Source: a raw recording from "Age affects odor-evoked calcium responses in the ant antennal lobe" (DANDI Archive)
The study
The authors image odour-evoked calcium signals in living ants (Ooceraea biroi, clonal line B; ie1-DsRed, ObirOrco-QF2, 15xQUAS-GCaMP6s) and ask whether odour coding differs between young, nurse-like ants (about two weeks) and older, forager-like ants (about two months). Five general odorants, two alarm pheromones or paraffin oil solvent were given; odours were at 3% or 48%.

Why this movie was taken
It is one of many recordings, one per odour trial; this 60-day-old worker got 48% ethylpyrazine, a general odorant, triggered from 2.4 to 7.4 s. GCaMP6s reports calcium in Orco-positive olfactory sensory axons in the glomeruli. Right antennal lobe; up is lateral, right is anterior, though the picture may be rotated or mirrored. Top row: mean of 4 planes 25-70 µm deep; bottom: 4 planes 85-130 µm deep. Left: fluorescence; right: dF/F against the first 3 volumes (dark grey none, brighter a rise, black a fall). 40 volumes, 1.21 s apart, 0-47.18 s; 0.385 µm per pixel. Only 8 of 33 planes are used, so some glomeruli are missed. Aligned in x and y only: depth shifts can cause flicker or mottling, and bleaching slow dimming. Not chosen for its content; may be uneventful.

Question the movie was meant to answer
Does calcium in the antennal lobe change around the ethylpyrazine stimulus in this older ant and, if so, where, when and for how long?

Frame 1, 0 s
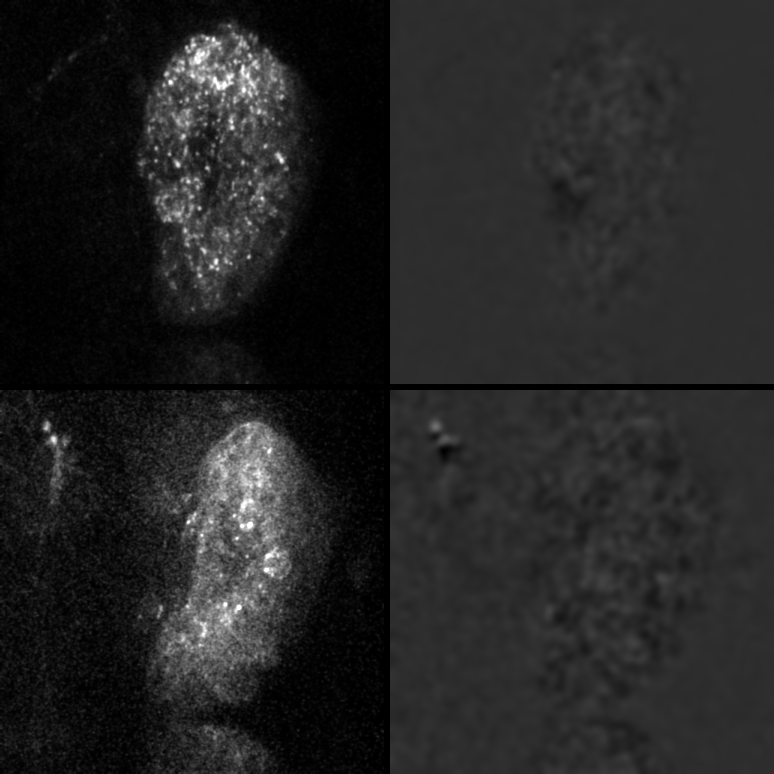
The antennal lobe here is the ant's first olfactory relay, seen through the axon terminals of its Orco-positive sensory neurons. In insects generally, neurons sharing an odorant receptor send axons from the antenna to the same glomerulus, where they synapse onto projection neurons and local interneurons. An odorant that opens the receptor-Orco channels makes the neurons fire, and calcium entering their terminals drives transmitter release. GCaMP6s reports that calcium, so this trial asks which glomeruli ethylpyrazine recruits in an older worker, and for how long. Projection neurons and interneurons are unlabelled, so their activity stays out of sight.

At 0 s, before the odour, the sensory axons are at rest. Their basal GCaMP fluorescence fills the lobe at both depths, with many bright puncta and a few rounded outlines that are probably glomeruli; the puncta may be axonal varicosities or, at this age, autofluorescent granules. No glomerulus-sized patch stands out in dF/F, only fine mottling and a faint dip near one edge of the shallow lobe. This volume belongs to its own baseline, so near-zero values are expected. The paired rise and fall on the bright process outside the deep lobe suggests slight movement rather than calcium entry.

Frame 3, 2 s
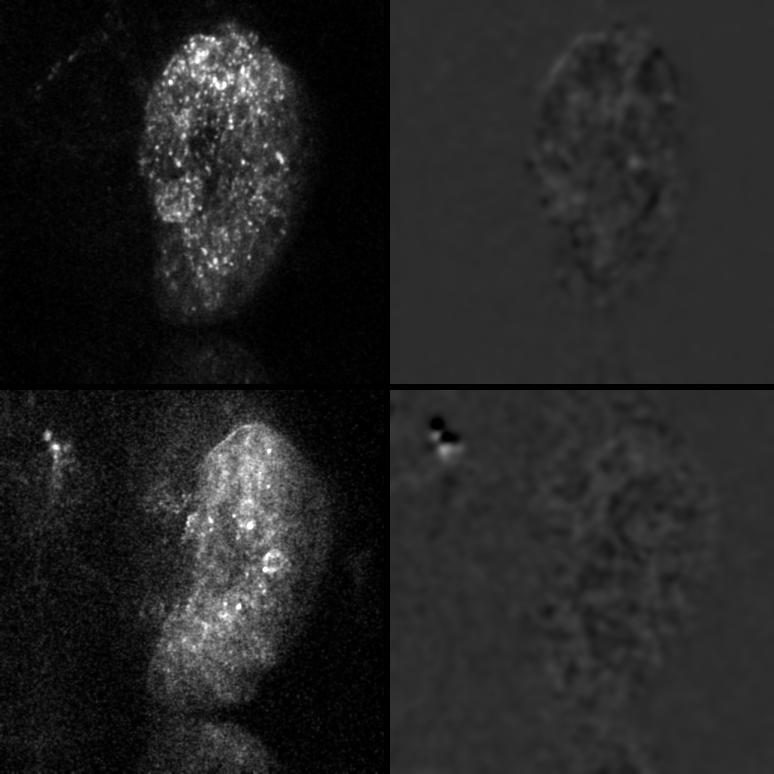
The Orco-positive axons remain near rest as the odour pulse is about to begin. This volume falls almost exactly at the 2.4 s trigger, and ethylpyrazine must still reach the antenna, enter the sensilla and open receptor-Orco channels before the terminals can fire, so silence is expected. No glomerulus rises as a unit at either depth: dF/F shows only weak mottling and thin paired edges along the shallow lobe's rim, which point to tissue shifting slightly.

One rounded, probable glomerulus at the edge of the shallow lobe looks somewhat fuller than at 0 s, where the faint dip lay. Spontaneous firing could do this, but a small depth shift is at least as likely. On the process outside the deep lobe, the rise and fall have swapped sides, strengthening the movement reading. As the last of the three baseline volumes, this one sets the noise level that an odour response must exceed.

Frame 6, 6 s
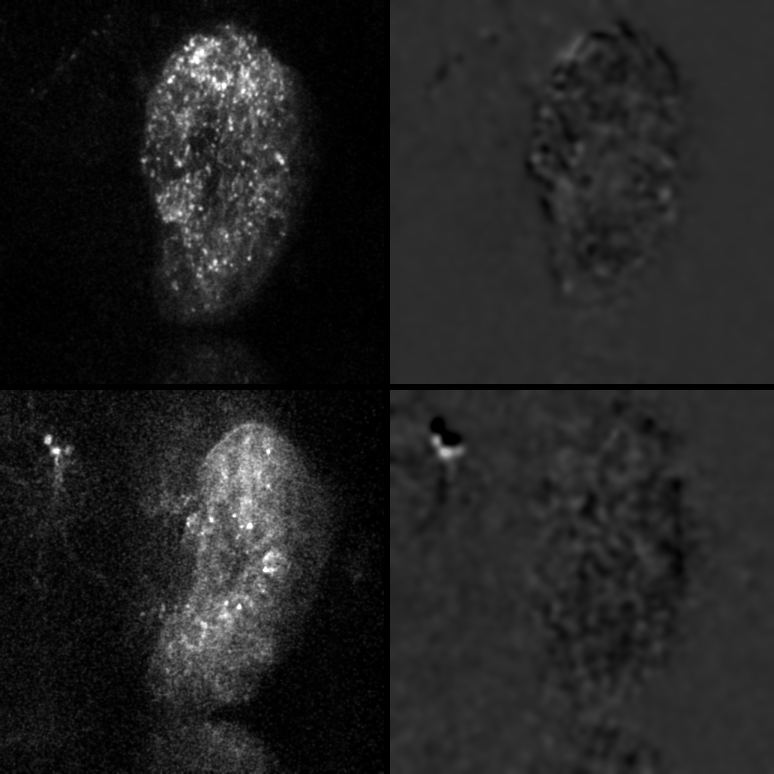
The sensory axons have had about 3.6 s of the ethylpyrazine pulse, yet no glomerulus at either depth shows a convincing calcium rise. Since firing in one receptor class should load a whole glomerulus with calcium together, a response ought to be a compact patch that persists across volumes. Instead most of dF/F holds fine mottling that rearranges from one volume to the next. One spot near a flank of the shallow lobe has risen by about 13%, but it is only punctum-sized.

By 6 s the deep lobe is about 5% dimmer, most clearly in a strip along one flank, and the shallow rim carries thin dark and bright edges. Odour-driven suppression of resting activity could lower calcium, but signal hugging the border fits tissue shifting better. The rounded glomerulus at the shallow edge stays slightly full, 4% above baseline after 9% at 3.6 s. That rise began before the odour, so it is not clearly a response.

The silence is not a dead sensor: in another trial on this ant, 3-hexanone had raised a deep glomerulus by about 30% at this time. Ethylpyrazine may act later; in one other ant of this study it lifted a single deep glomerulus only from about 8 s. Its glomeruli could also lie in unsampled planes.

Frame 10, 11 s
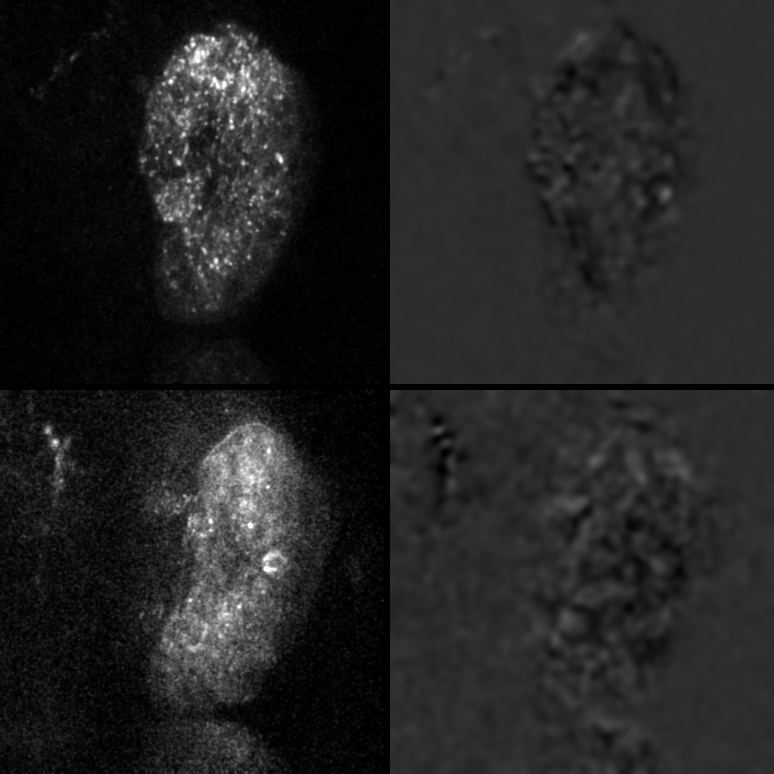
The pulse ended at 7.4 s, and one deep glomerulus may now be starting to gain calcium. A patch near the end of the lobe, on its dimmer flank, was at baseline until 8.5 s, then stood about 10% above it at 10 s and 14% at 11 s. A lag of some 7 s from the trigger is long but not unusual here: in two other ants of this study ethylpyrazine lifted one deep glomerulus, from about 6 s in one and 8 s in the other. In fly sensory axons, too, many responses appear only after the odour ends (PMC5960692).

At 11 s the patch is no stronger than several other weak, broad rises in the deep lobe, most of them absent one volume earlier. A ring-like outline, probably one glomerulus's rim, has sharpened, other rounded outlines have emerged, and the process outside the lobe has changed shape. Together these suggest a depth shift bringing different neuropil into the planes, which could explain the patch as well. If a glomerulus is activated, its rise should hold its place and outlast the others.

The small shallow flank spot is still raised, now by about 20%. It is smaller than a typical glomerulus and has a dark patch beside it, so displaced puncta are at least as likely.

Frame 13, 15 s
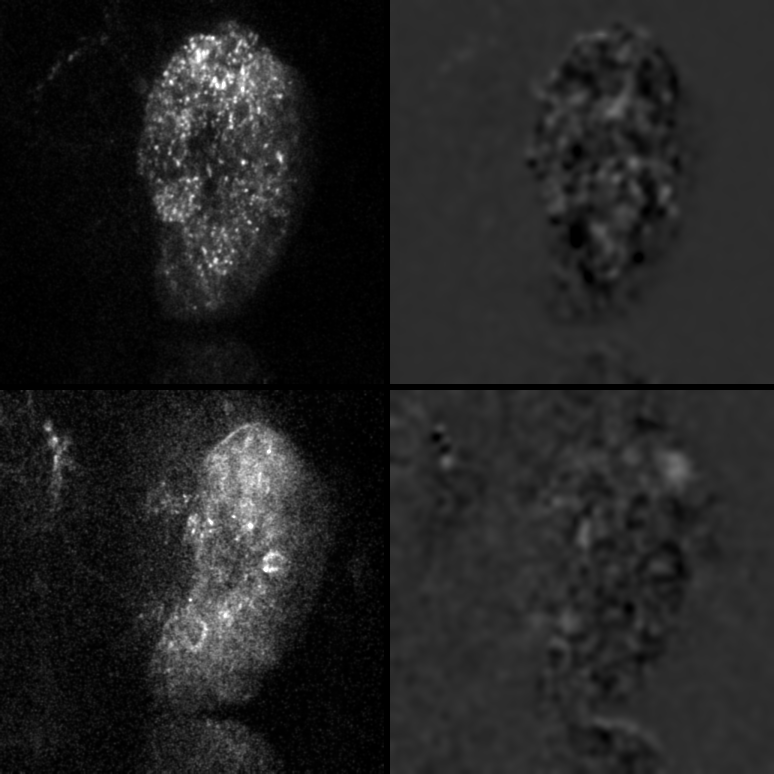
One deep glomerulus is now probably gaining calcium. Its patch, near the end of the lobe on the dimmer flank, climbed from about 12% above baseline at 12 s to 32% at 15 s. It is compact, roughly 10 µm across, and stands clear of every other rise in the lobe. Holding its place while strengthening for several volumes is what co-firing terminals of one receptor class should do.

The rise comes after the pulse, so lingering odorant, slow receptor kinetics or an offset response would have to drive it. Such timing is not foreign to ants: in Camponotus, projection-neuron calcium sometimes peaks only after the odour ends (PMC2841603), though by less than a second after a one-second pulse. In another trial on this ant, 3-hexanone raised a glomerulus at this same spot, so the patch lies on neuropil that can respond. Neuropil moving into the planes remains possible, because a low baseline exaggerates dF/F.

Movement is clearly continuing: the shallow lobe's mottling has coarsened into mixed rises and falls, and another rounded outline in the deep lobe has sharpened. Most other deep rises from 11 s have weakened or changed shape, supporting the depth-shift reading for them.

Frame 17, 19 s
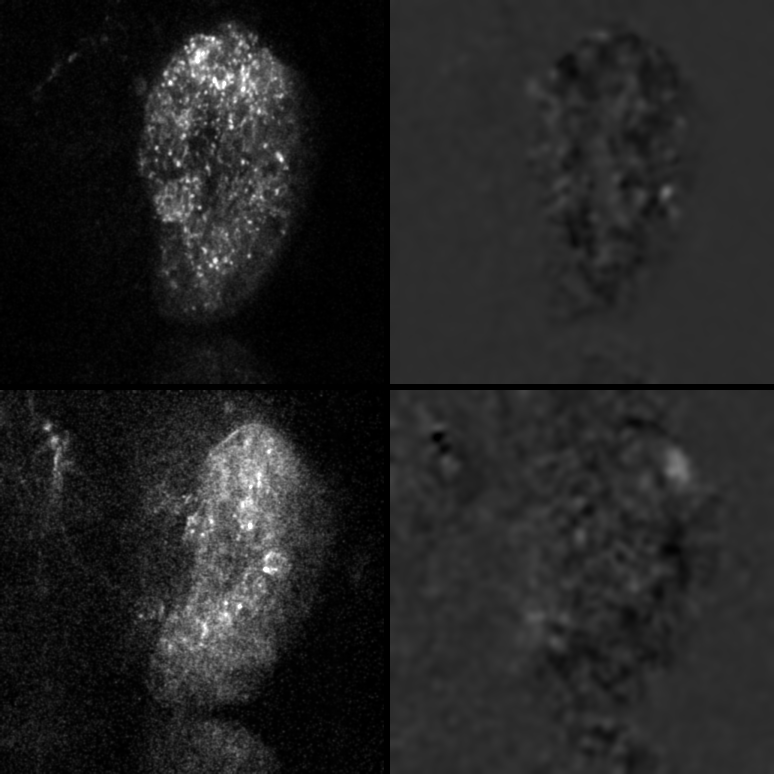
The candidate deep glomerulus has kept its signal and is still gaining slightly, from about 32% above baseline at 15 s to 37% at 19 s. GCaMP6s alone would not usually hold a signal this long after firing stopped, so calcium must keep entering, perhaps because odorant lingers at the receptors. A plateau does not count against the odour: in two other ants of this study, one deep glomerulus rose to ethylpyrazine and then stayed high throughout this period. The patch's outline changes, spreading into a hook near 17 s and then becoming elongated, while the flank beside it darkens. Shifting neuropil therefore probably shapes the patch, and may contribute to its strength.

Depth movement is clearer elsewhere: the ring-like glomerular rim in the deep lobe fades by 19 s, as a cluster of puncta becomes visible just outside the nearby border, matching a weak new rise there. In the shallow lobe, the coarse mottling of 15 s quickly becomes finer. The small flank spot has stayed raised by about 20-30% throughout, but it remains punctum-sized, so a displaced punctum is likelier than a whole glomerulus firing.

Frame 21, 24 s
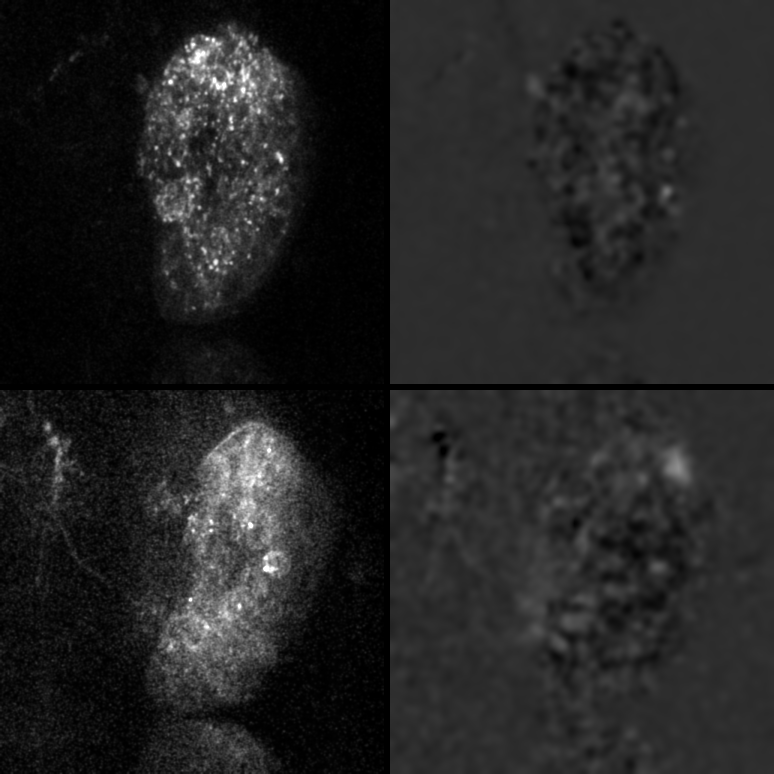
The candidate deep glomerulus is still strengthening at 24 s, almost 17 s after ethylpyrazine ended. Its patch is compact again, holds its place and now stands about 44% above baseline, up from 37% at 19 s, while the neuropil just around it is up only about 5%. Such a slow climb needs continued calcium entry, for example through odorant that leaves the sensilla slowly. Ant responses can carry a prolonged tonic component after the odour ends, as Camponotus projection neurons do (PMC2841603), though usually over seconds. Brighter neuropil settling into these planes could add to the signal.

The patch barely changes while nearby neuropil shifts in depth between 23 and 24 s, which favours activity over displacement. At 24 s a fine process sharpens outside the deep lobe, the puncta beyond the opposite border have gone, and the weak rise there becomes diffuse. That loss links the weak rise to structures leaving focus. The lobe's mottling also coarsens into mixed rises and falls. In the shallow lobe, the small flank spot persists throughout, but no glomerulus rises as a unit.

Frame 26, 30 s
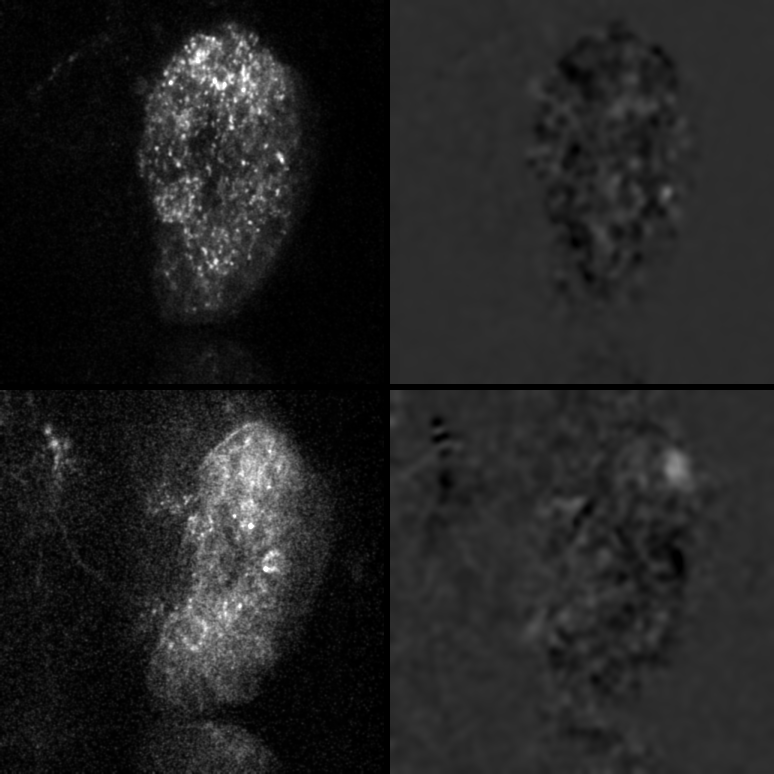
The candidate deep glomerulus has reached a plateau by 30 s, almost 23 s after ethylpyrazine ended. Its patch stays compact and in place at about 40-47% above baseline, varying no more than the flicker between volumes. GCaMP6s would need continued calcium entry to report this, so a brief transient is unlikely, but a sustained odour response is not: ethylpyrazine held one deep glomerulus high at this time in two other ants of this study. Tonic firing driven by lingering odorant is therefore the leading reading, with brighter neuropil in the planes as the rival.

The tissue is still shifting in depth. The process outside the deep lobe brightens at 25-27 s, then falls below baseline by 30 s, while the puncta beyond the lobe's border reappear and the ring-like glomerular rim is crisp again. The patch barely follows these changes, which supports ongoing activity. Along the same flank, however, a fall deepens to a compact dark area, about 20% below baseline by 30 s; suppressed terminals or lasting displacement could cause it.

The shallow axons show no glomerulus-wide rise, only the same small flank spot.

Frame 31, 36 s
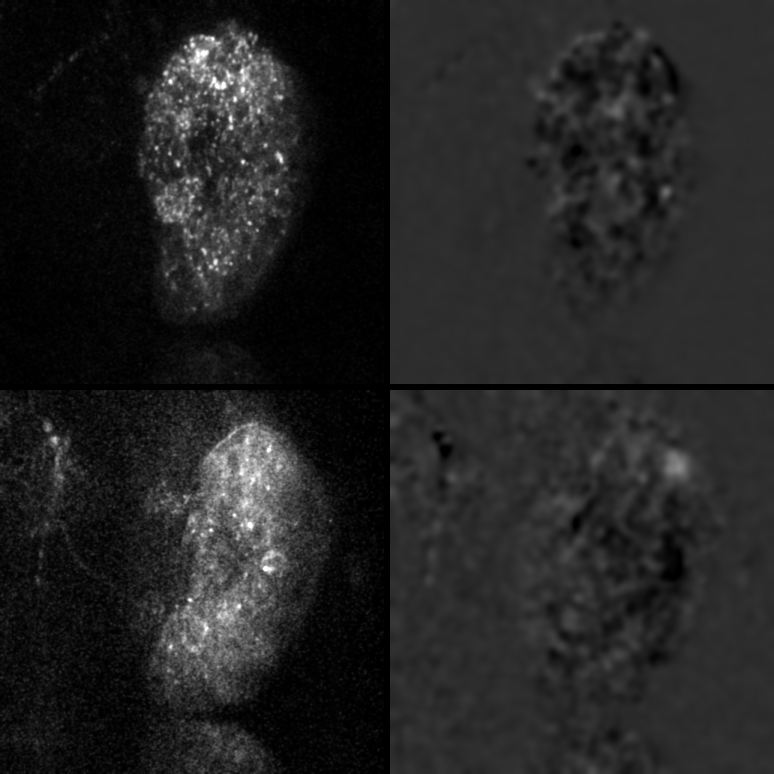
The candidate deep glomerulus remains raised at 36 s, almost 29 s after ethylpyrazine ended. Its patch stays in place; it was strongest at 33 s, about 51% above baseline, and has stood near 42% since 34 s. The difference is close to the flicker between volumes, so I would not yet call it recovery. Calcium entry would have to be nearly tonic to explain this. That is unusual for a 5 s pulse, but matches what ethylpyrazine does to one deep glomerulus in two other ants of this study, so sustained activity is at least as good a reading as a lasting depth offset.

The dark area on the same flank varies little in depth, about 20-24% below baseline, but changes outline and is broader at 34-36 s. Suppressed terminals could fluctuate this way, but tissue movement is more likely: the process outside the lobe shows the same paired fall and rise at 31 and 35 s, as if it repeatedly shifts through similar positions. The ring-like glomerular rim also looks more complete at 36 s.

In the shallow lobe, the mottling coarsens again and a thin fall follows the rim, but no glomerulus rises as a unit.

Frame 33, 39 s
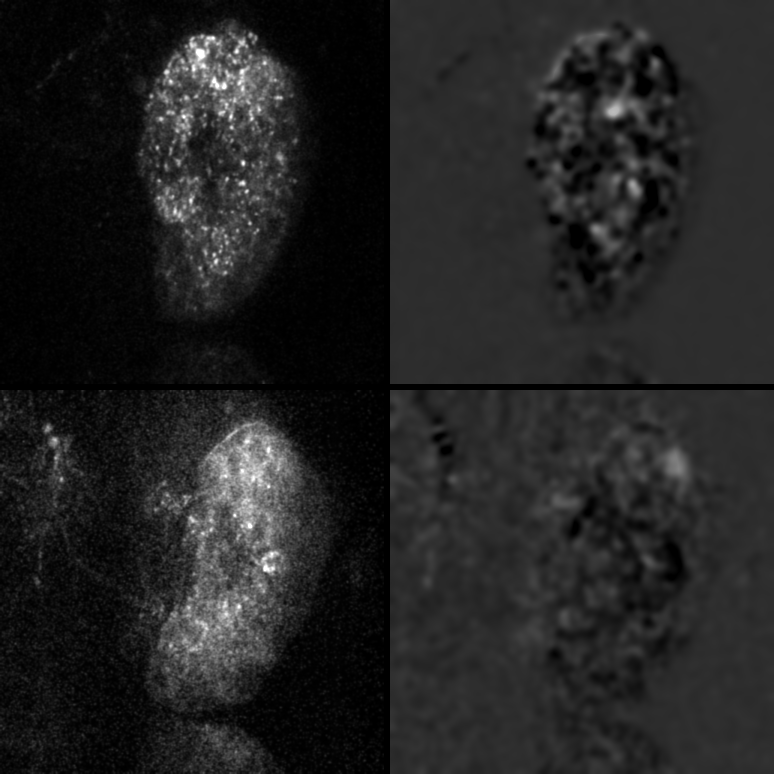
The antennal lobe is shifting in depth again, this time most strongly at the shallow level, and the sensory axons show no new response to ethylpyrazine. Between 36 and 39 s the shallow mottling coarsens into intense rises beside falls. The strongest rise grows in place over three volumes, as co-firing terminals might make it do, but it is small, lies among falls and comes almost 32 s after the pulse. A thin process outside the lobe dims at the same time, and a bright punctum on the flank disappears along with the small spot there. Structures leaving focus explain these changes together, and strengthen the reading of that spot as displaced puncta.

At the deep level, a fine process reaching the lobe sharpens at 38 s and fades by 39 s, while the ring-like rim becomes less complete. Despite this, the candidate glomerulus stays raised: it dips to about 27% above baseline at 38 s, as the deep lobe moves, and is back near 39%, though elongated, at 39 s. A dip that comes and goes with the movement is what an active glomerulus sliding partly out of focus would show. Displaced neuropil could do the same, so this dip does not separate them.

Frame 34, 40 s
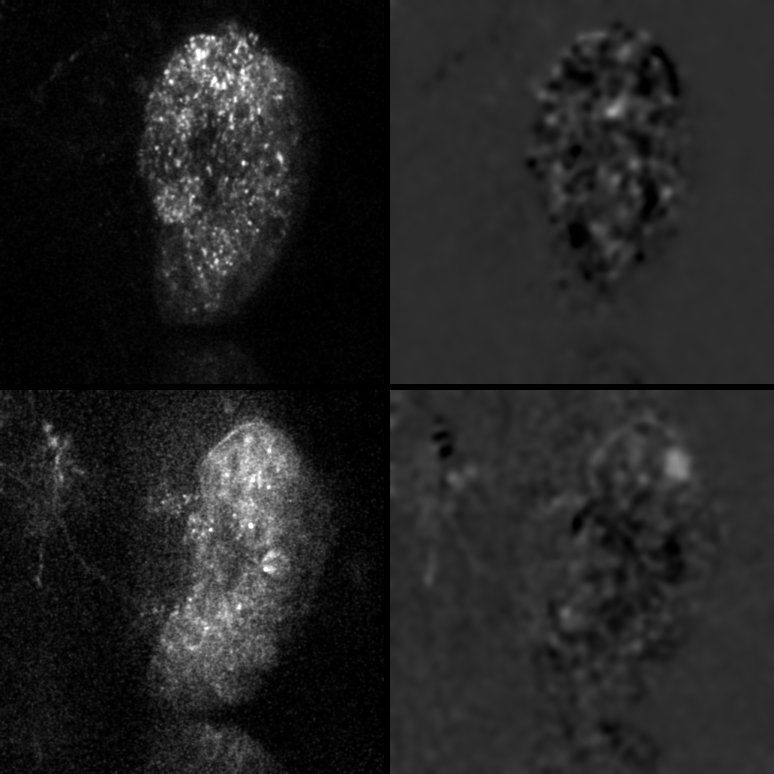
The shallow lobe is partly returning toward its earlier depth, and its sensory axons still show no glomerulus-wide response, 33 s after ethylpyrazine ended. Many rises and falls weaken together within one 1.2 s volume, and the thin process outside the lobe recovers much of its lost signal. Calcium clearance could dim the rises, but it would not restore the neighbouring falls, so tissue moving back explains both. The strongest shallow rise from 39 s stays in place but is smaller and dimmer; it could still be local calcium, though it fades along with the mottling. A thin fall along the rim has become more continuous, so the return is incomplete.

In the deep lobe, the fine process outside sharpens again and the ring-like rim looks more open. The candidate glomerulus is compact once more and about 47% above baseline, stronger than at 39 s, so the weakening at 38 s was not recovery. It returns to full strength whenever the planes settle, as a glomerulus with sustained calcium should, although a standing depth offset would also come back.

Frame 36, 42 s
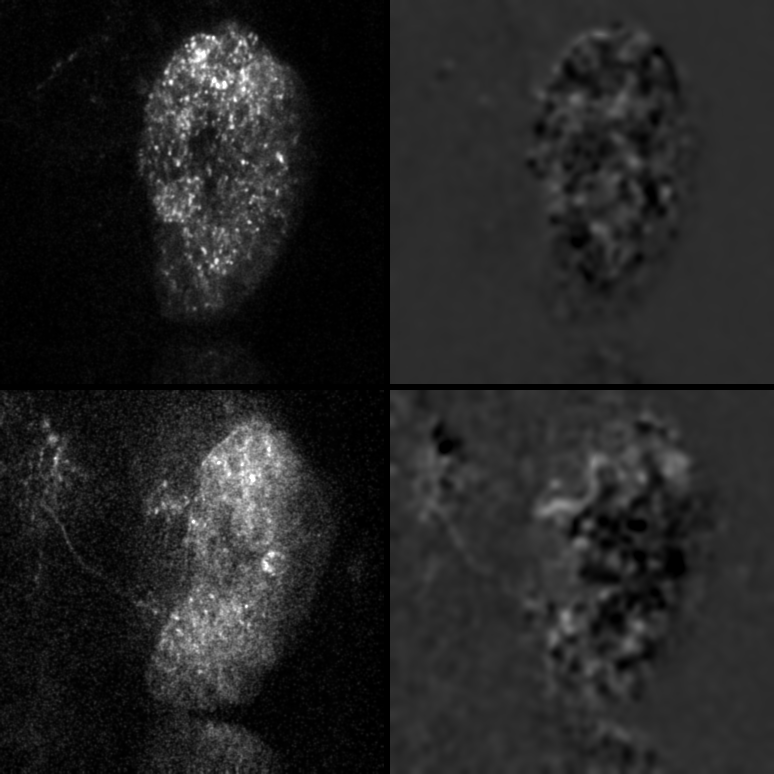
The deep antennal lobe shifts abruptly in depth between 41 and 42 s, almost 35 s after ethylpyrazine ended. A curved band of rise appears along the lobe border while falls spread through its middle. Synchronized firing could raise calcium this fast, but a band following the border and continuing onto the puncta outside suggests different tissue entering the planes. Those puncta gather into a clearer cluster, the fine process can be followed to the lobe, and many bright puncta inside it fade. The falls therefore need not mean suppressed axons.

The candidate glomerulus stays compact at 41 s, then becomes dimmer and more diffuse with this shift. Falling calcium could contribute, but the coincidence favours displacement; one volume is not recovery.

The shallow return I described at 40 s was brief: rises and falls both intensify at 41 s and weaken at 42 s. The strongest shallow rise follows them, making independent glomerular firing less likely.

